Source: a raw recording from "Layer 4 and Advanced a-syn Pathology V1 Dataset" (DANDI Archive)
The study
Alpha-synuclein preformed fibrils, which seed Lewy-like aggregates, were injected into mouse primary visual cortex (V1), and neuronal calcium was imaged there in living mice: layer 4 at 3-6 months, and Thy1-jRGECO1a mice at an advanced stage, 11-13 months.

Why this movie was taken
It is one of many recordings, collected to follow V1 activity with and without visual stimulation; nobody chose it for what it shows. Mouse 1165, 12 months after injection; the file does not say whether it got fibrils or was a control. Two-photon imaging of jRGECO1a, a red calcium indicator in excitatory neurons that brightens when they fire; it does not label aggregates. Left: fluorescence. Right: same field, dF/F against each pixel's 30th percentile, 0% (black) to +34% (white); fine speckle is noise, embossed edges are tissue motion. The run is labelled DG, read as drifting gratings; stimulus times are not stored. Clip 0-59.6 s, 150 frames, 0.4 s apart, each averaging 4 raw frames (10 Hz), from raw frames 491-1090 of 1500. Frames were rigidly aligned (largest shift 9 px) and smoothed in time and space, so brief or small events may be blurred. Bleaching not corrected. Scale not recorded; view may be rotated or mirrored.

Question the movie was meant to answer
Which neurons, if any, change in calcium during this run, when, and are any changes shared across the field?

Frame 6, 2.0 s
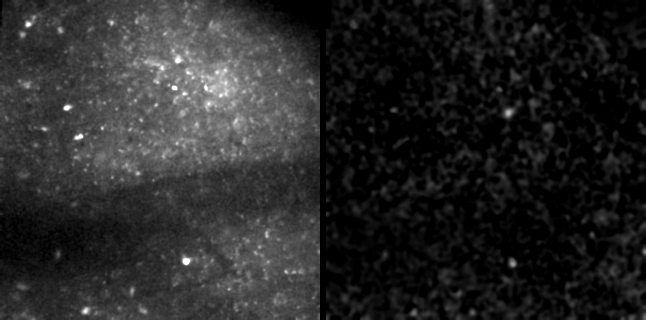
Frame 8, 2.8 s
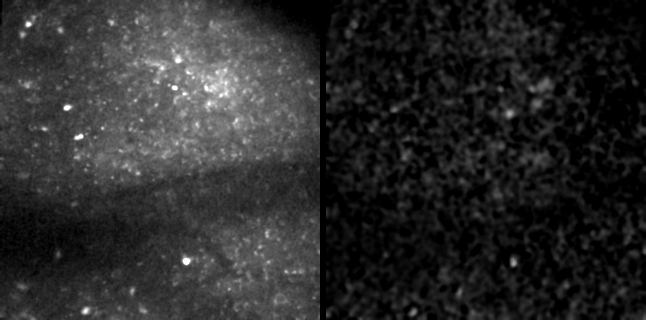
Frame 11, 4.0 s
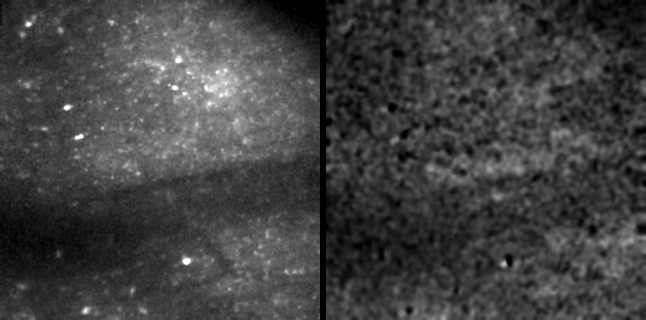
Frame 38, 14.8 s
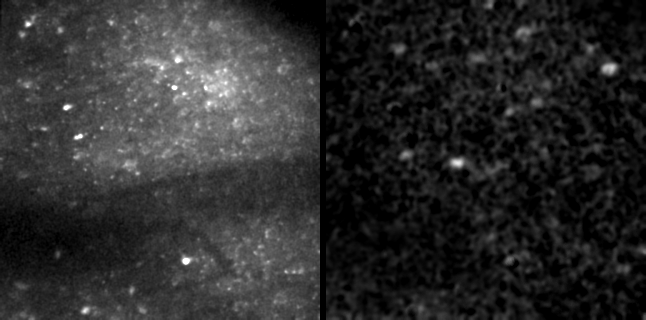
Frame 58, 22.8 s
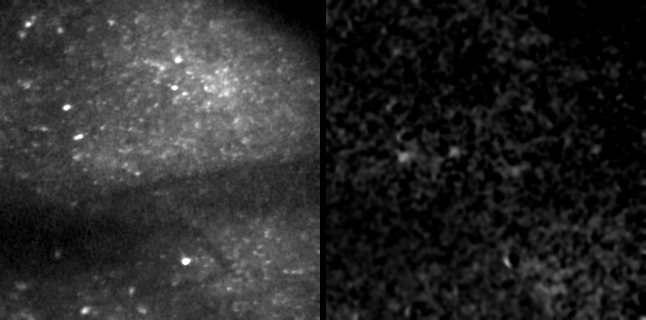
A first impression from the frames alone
Single cells or thick dendrites often fire about 1-2 s before the shared neuropil surge. Many isolated rises fall in the quiet part of the 4 s cycle, before the neuropil peak: 2.0 s (surge 3.6), 6.4-6.8 (7.6), 14.0-14.8 (15.6), 29.6 and 30.4-31.2 (31.6), 50.0-50.4 (51.6), and 58.0-58.4 (59.6). In the kymograph the border cell's first and last events also start before the field-wide band. If gratings set the rhythm, the cells could answer one stimulus epoch (onset or drift) and the neuropil another (offset, a luminance change, or slower feedback and neuromodulatory input). OFF responses in V1 are established, but their role here is inference. Some events (20.0, 35.6, 47.6 s) coincide with the surge, so the lead is a tendency. The neuropil surge may therefore not simply be the summed output of the cells seen.

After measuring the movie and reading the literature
Most cells do not fire before the surge
In a mouse visual cortex that brightens every 4 seconds, cell-sized flashes on average begin together with the shared background glow, not 1-2 seconds before it, although a minority of spots (5 of 16 that flash repeatedly) may be early in this recording.

Two tests that would settle this cannot be run: stimulus times are not stored, and the unsmoothed 10 Hz frames were not available. What follows concerns timing between cells and field, not cause.

The visual cortex in this clip brightens across the field every 4.0 s, with a weaker 2 s component. The rhythm is in all three other grating runs opened and in neither spontaneous run, so a stimulus-driven rhythm is the natural inference.

The first reader saw compact spots light up before the surge. Several are real: cell-like sites at 7.2, 14.8, 29.6, 50.0 and 58.8 s. The spots at 2.0 s are doubtful, lying at permanently bright puncta.

A general lead of 1-2 s is not there. The 76 events with a measurable onset begin on average 0.15 s before the field's half-rise (95% CI from 0.54 s before to 0.27 s after). Thirteen of 76 start 1-2 s before it and 6 start at least 1 s after. Event rate and field correlate best at zero lag. All 42 synthetic events with the field's own time course were recovered without material shift. The border cell starts before the field in four events and after it in four. None of the other three grating runs shows a general lead.

The rule probably appeared because cell onset was compared with the neuropil peak: 23 of 76 events look 1-2 s early that way. Minor field rises accompany four cited events, and one cycle supplies 341 of 554 early active pixels.

Some measurements went the other way. Of 16 sites with repeated events, 5 are consistently early and none late (p=0.041, unadjusted). Active area before surges exceeds that after, though not by cycle (p=0.17), and long-lasting events lean early. The second run of this mouse has 4 early sites of 51, more than shuffling among sites gives (p=0.037) but not more than rotated trains give (p=0.88). A minority of early cells is therefore possible, not shown.

Processing: averaging four frames and 1-2-1 smoothing blur timing by about 0.4-0.8 s but treat cells and field alike. The 60 s excerpt gives 15 cycles, so one busy cycle weighs heavily. Local background subtraction can create antiphase sites, and the display hides spots during surges.

Closest print is PMC5519560: in V1 with gratings, neuropil is more reliable than cells and not the simple sum of nearby ones. No source paper was found. Nothing here bears on alpha-synuclein, since this mouse's injection is unknown.

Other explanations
(1) A minority of cells answers another part of the stimulus cycle, and most follow the surge. For: 5/16 repeating sites early, 0 late (p=0.041 in both nulls, unadjusted). Across the four grating movies 11/100 early, 0 late, 23 in phase. Against: the early window has four phase bins and the late one three; 513 and 528 do not exceed the rotation null; pixelwise 4 s locking in this clip shows no excess at -3 to 0 frames before the field (3,3,7 against 31 in phase, snr>12), and antiphase sites (14 and 7 at the extremes) may be over-subtracted background. About 35%; compatible with the best explanation.
(2) General cell lead, neuropil late through feedback or neuromodulation: mean 1-2 s lead excluded by the CI. Under 5%.
(3) Motion or static puncta: probable for the 2.0 s spots; not for the compact events at 7.2, 14.8 and 58.8 s, with shifts of 0.2-0.32 px. Under 5% as a whole account.
(4) Smoothing: see full report; cannot make a 1-2 s lead, limits precision to about 0.4-0.8 s.
(5) Different preferred orientations on different cycles: likely for the sparseness, untestable without stimulus order.

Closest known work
Nearest: PMC5519560 (opened): two-photon mouse V1, moving gratings. Neuropil is more reliable than cells (Fano factor 5-20 times smaller) and 'does not simply reflect the linear sum of nearby cell activity'. Same: the finding's last inference. Different: OGB/GCaMP6s, no fibrils, no cell lead in the passages read. What is left as new: only possible early cells in 5/16 sites, unproven.
PMC4537103 (opened): grating flashes evoke early and late responses in mouse V1. Same: two responses per stimulus. Different: patch clamp and Fura-2, no neuropil comparison in the passages read.
PMC6181368 (opened): Thy1-jRGECO1a, V1 half-decay 110-180 ms under anaesthesia, so indicator kinetics are unlikely to give a 1-2 s difference.
PMC8643497 (opened): cortical calcium imaging after alpha-synuclein seeding; neuropil removed as contamination; no such timing in the passages read.
PMC6338468 (not opened, abstract): neuropil precedes somata in striatal interneurons, the opposite order.

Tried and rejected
Tests needed and run: onset offset with cycle bootstrap, repeated-site test with two nulls, surge lags and injection, cross-correlation with circular shifts, active area by cycle, pixelwise locking with a control frequency. Needed but impossible here: alignment to stimulus times; unsmoothed 10 Hz frames; orientation order. Tests leaning towards a lead, kept in view: strict filter, 22 long-lasting events, active area (not significant by cycle), repeating sites (p=0.041, not adjusted for several tests). The same long-lasting selection in 513 gives 37 of 72 at phases 9-0.

